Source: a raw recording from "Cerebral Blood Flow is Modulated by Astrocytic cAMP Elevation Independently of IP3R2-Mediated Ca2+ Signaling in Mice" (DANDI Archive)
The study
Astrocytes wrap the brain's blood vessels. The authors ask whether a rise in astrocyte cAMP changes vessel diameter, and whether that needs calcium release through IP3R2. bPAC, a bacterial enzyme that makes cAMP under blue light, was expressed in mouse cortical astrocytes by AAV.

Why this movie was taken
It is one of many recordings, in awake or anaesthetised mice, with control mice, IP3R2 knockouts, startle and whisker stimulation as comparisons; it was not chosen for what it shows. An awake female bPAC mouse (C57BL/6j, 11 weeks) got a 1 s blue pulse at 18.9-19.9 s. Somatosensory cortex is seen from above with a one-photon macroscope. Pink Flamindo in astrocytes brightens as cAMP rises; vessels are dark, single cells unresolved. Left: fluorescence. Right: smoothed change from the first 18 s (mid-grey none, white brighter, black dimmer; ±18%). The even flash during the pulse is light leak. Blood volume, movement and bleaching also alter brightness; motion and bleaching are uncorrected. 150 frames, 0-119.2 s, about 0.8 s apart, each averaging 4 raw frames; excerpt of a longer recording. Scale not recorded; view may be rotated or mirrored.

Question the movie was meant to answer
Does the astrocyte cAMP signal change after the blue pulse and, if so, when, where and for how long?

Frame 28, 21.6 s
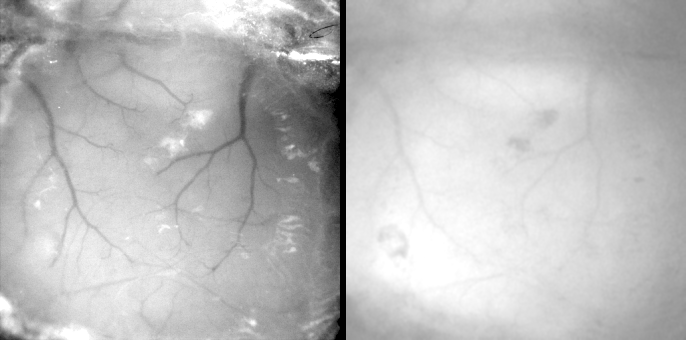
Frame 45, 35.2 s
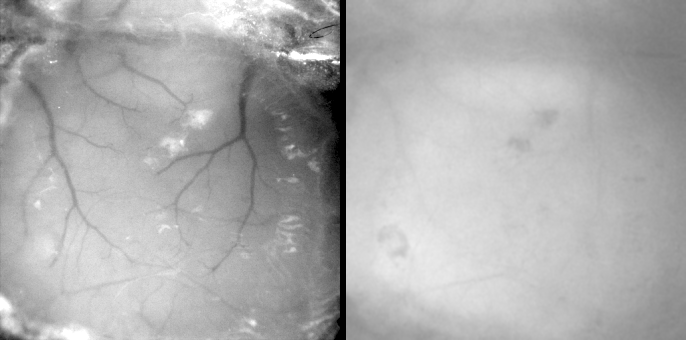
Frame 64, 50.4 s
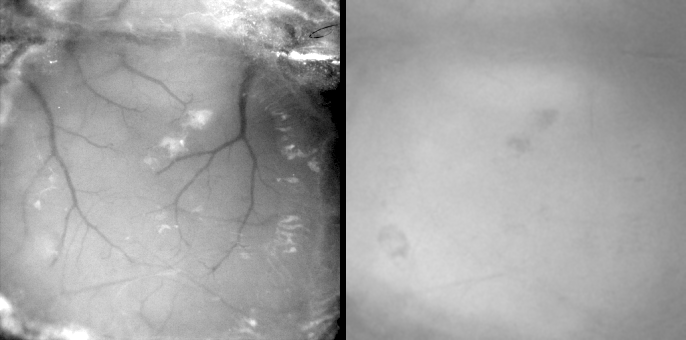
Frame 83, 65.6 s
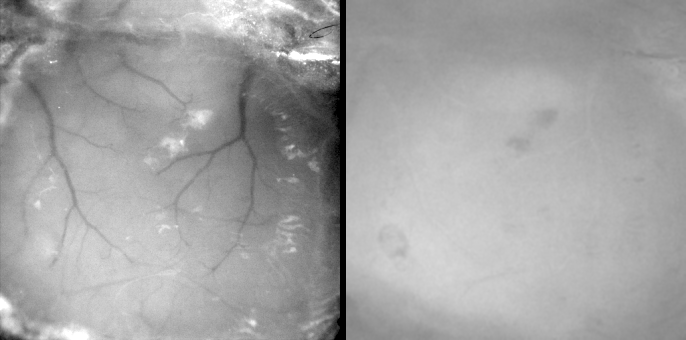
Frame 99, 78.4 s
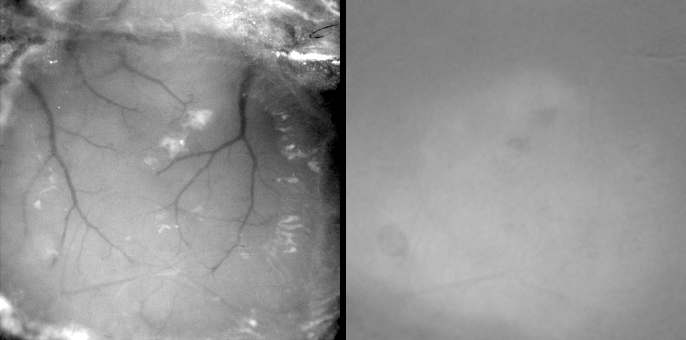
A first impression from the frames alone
Early amplitude and late persistence have different maps, as expected if Pink Flamindo was near its ceiling at first. Seen: at 20.8-23.2 s the excess is strongest beside one vessel tree, but by 91-112 s that area is at baseline and the residue sits in lower central cortex, nearer the flash maximum. The regions therefore swap rank, which one shared decay curve with different amplitudes cannot produce. The signal is already high in the first leak-free frames and then holds a shelf to about 25 s instead of climbing, although bPAC activity is reported to fade over about 10 s. Inference: the reporter may have been near saturation early, so the early map would show usable reporter fraction (expression versus background) and the late map would show cAMP dose. The true cAMP peak and half-life would then be hidden, and the half-fall at about 60 s would overstate how long cAMP itself stays half-raised. Uneven phosphodiesterase activity, bleaching or regional blood volume are alternatives.

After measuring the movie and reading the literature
Brightest early, but not longest-lasting cAMP signal
After a one-second blue flash, the brain area whose astrocyte cAMP reporter brightened most was not the area that stayed bright longest, clearly so in two of three mice; the long-lasting glow lay where the blue light was strongest, which could mean the reporter was near its maximum at first, but that cause was not tested directly.

The cause was not tested directly, and one prediction of reporter saturation failed. Graded pulses in one brain state and a measured reporter maximum are missing. Saturation should give a longer shelf after more light; this was seen in 0 of 4 one-second movies.

What is seen is solid in this movie. After the flash, lower-left cortex leads lower-central cortex by 2.8%; by 89-103 s it trails by 2.1%, against a baseline scatter of 0.2%. Of 10,056 pairs of places that differ clearly at both times, 40% swap rank, against 0% between alternate frames. The mismatch is clear in 2 of 4 other bPAC movies (309 and 238) and weak in 222 and the 200 ms recording: 2 of 3 mice. The control does not respond. 

Could processing have made it? Drift is at most 0.05 pixel. The change panel clips the early maximum, but an unclipped map from the fluorescence panel gives the same result. Averaging four frames mixes light leak into frames 25-26 only; later frames were used. Smoothing cannot reverse ranks. Bleaching is uncorrected, yet late drift spans under 1% in the control and in the same mouse after 200 ms. The excerpt ends at 119 s, so full recovery is not seen. One-photon images sum depth and vessels, so reporter, tissue background and blood remain mixed.

Persistence follows the blue-light map (late 0.94, half-fall 0.91), while early amplitude hardly does (0.26). Similar raw trends hold in 4 of 4 one-second movies, but after removing a broad position surface the half-fall link is only -0.07 to 0.29. Light and enzyme dose cannot be separated.

In the one mouse with two pulse lengths, a five-times shorter pulse gave no smaller response but a half-fall near 29 s, not 44-56 s; that animal was anaesthetised for the short pulse. All four one-second movies stop climbing by the first leak-free frame, whereas the 200 ms movie climbs 15% more. Within the latter, faster-filling places fall later (0.86), the sign expected from differing dose and not from differing removal.

Against this, the one-second fall is nearly linear and two to three times slower, and a saturation model fitted to the short pulse predicts too short half-falls and too large peaks. Overloaded or state-dependent cAMP removal probably contributes. I give saturation about 50%.

The nearest paper, on this reporter with this enzyme, already shows pulse-length-dependent amplitude and duration and sensor saturation in cells. What remains new is the different early and late maps in cortex. The source article could not be read. The value is chiefly as a caution: half-fall in such recordings need not be the lifetime of cAMP.

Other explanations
Overloaded phosphodiesterase (near zero-order removal at high cAMP), about 25% as main cause: dose-dependent duration and the near-linear 1 s fall fit it better than reporter saturation; does not by itself explain equal amplitudes. Not testable here. 
Wake versus anaesthesia as the cause of the 200 ms / 1 s difference: could explain points 2 and 3 above, but not the swap within one movie. 
Regional phosphodiesterase differences, about 10%: within the 200 ms movie the fill-fall sign is opposite to the model's prediction, but k varying 0.23-0.17/s in the fit means some contribution is not excluded. 
Ceiling upstream of the reporter (bPAC photosaturation), about 5%: would cap amplitude without lengthening duration. 
Blood volume or arousal, 7%: awake fluctuations and late bright vessels are seen; the control's late map spans only 0.8%, but a cAMP-driven vascular change would not appear in a control. 
Bleaching, drift, clipping or photoactivation, 3%: see checks. 
Percentages are judgements.

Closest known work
Nearest: PMC5544736 (opened), the Pink Flamindo paper. Same reporter and enzyme: in HeLa cells peak amplitude and duration depend on blue pulse length; forskolin+IBMX saturates it at ~2.5-fold; Kd 7.2 uM. Left as new: in mouse cortex, early amplitude and persistence have different maps, with persistence following the light. 
PMC13360413 (opened): another red cAMP sensor with bPAC-F198Y in HEK cells; plateau above 50% light, saturating pulses give a plateau and ~400 s recovery. Same in kind, no spatial map; it attributes the plateau to cAMP production. 
PMC8522238 (opened): bPAC tau 10.1 s; longer pulses give larger, longer currents in neurons. 
PMC2543107 (opened): dose-to-duration encoding beyond saturation, theory and yeast. 
PMC4630588 (opened): calcium indicators distort time courses by saturation. 
PMC6981284 (opened): Pink Flamindo in cortical astrocytes in vivo, 15% rise with 30 s noradrenergic stimulation; no bPAC. 
PMC4298566 (opened, no match to my search words): bPAC in sperm.

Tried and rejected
My first count of repeats was too generous: it included the 200 ms movie, whose early and late maps in fact agree fairly well (rho 0.73). 
Leak map from the 200 ms movie (frame 25 minus extrapolated response): rejected, negative values tracking response curvature. Frame 25 leak in 1 s movies: clipped at the centre; frame 26 minus 27 used, which can contain a little real response. A first block analysis failed on a type error. Pure time-shift and pure time-stretch: neither holds; after 200 ms t80, t50 and t20 move 52, 47 and 41% while fall width grows 31%. Hill n=2: fits 200 ms worse (rms 0.42-0.63% against 0.22-0.44%). Logistic fits to the 1 s movies reached non-physical baselines and were not used.

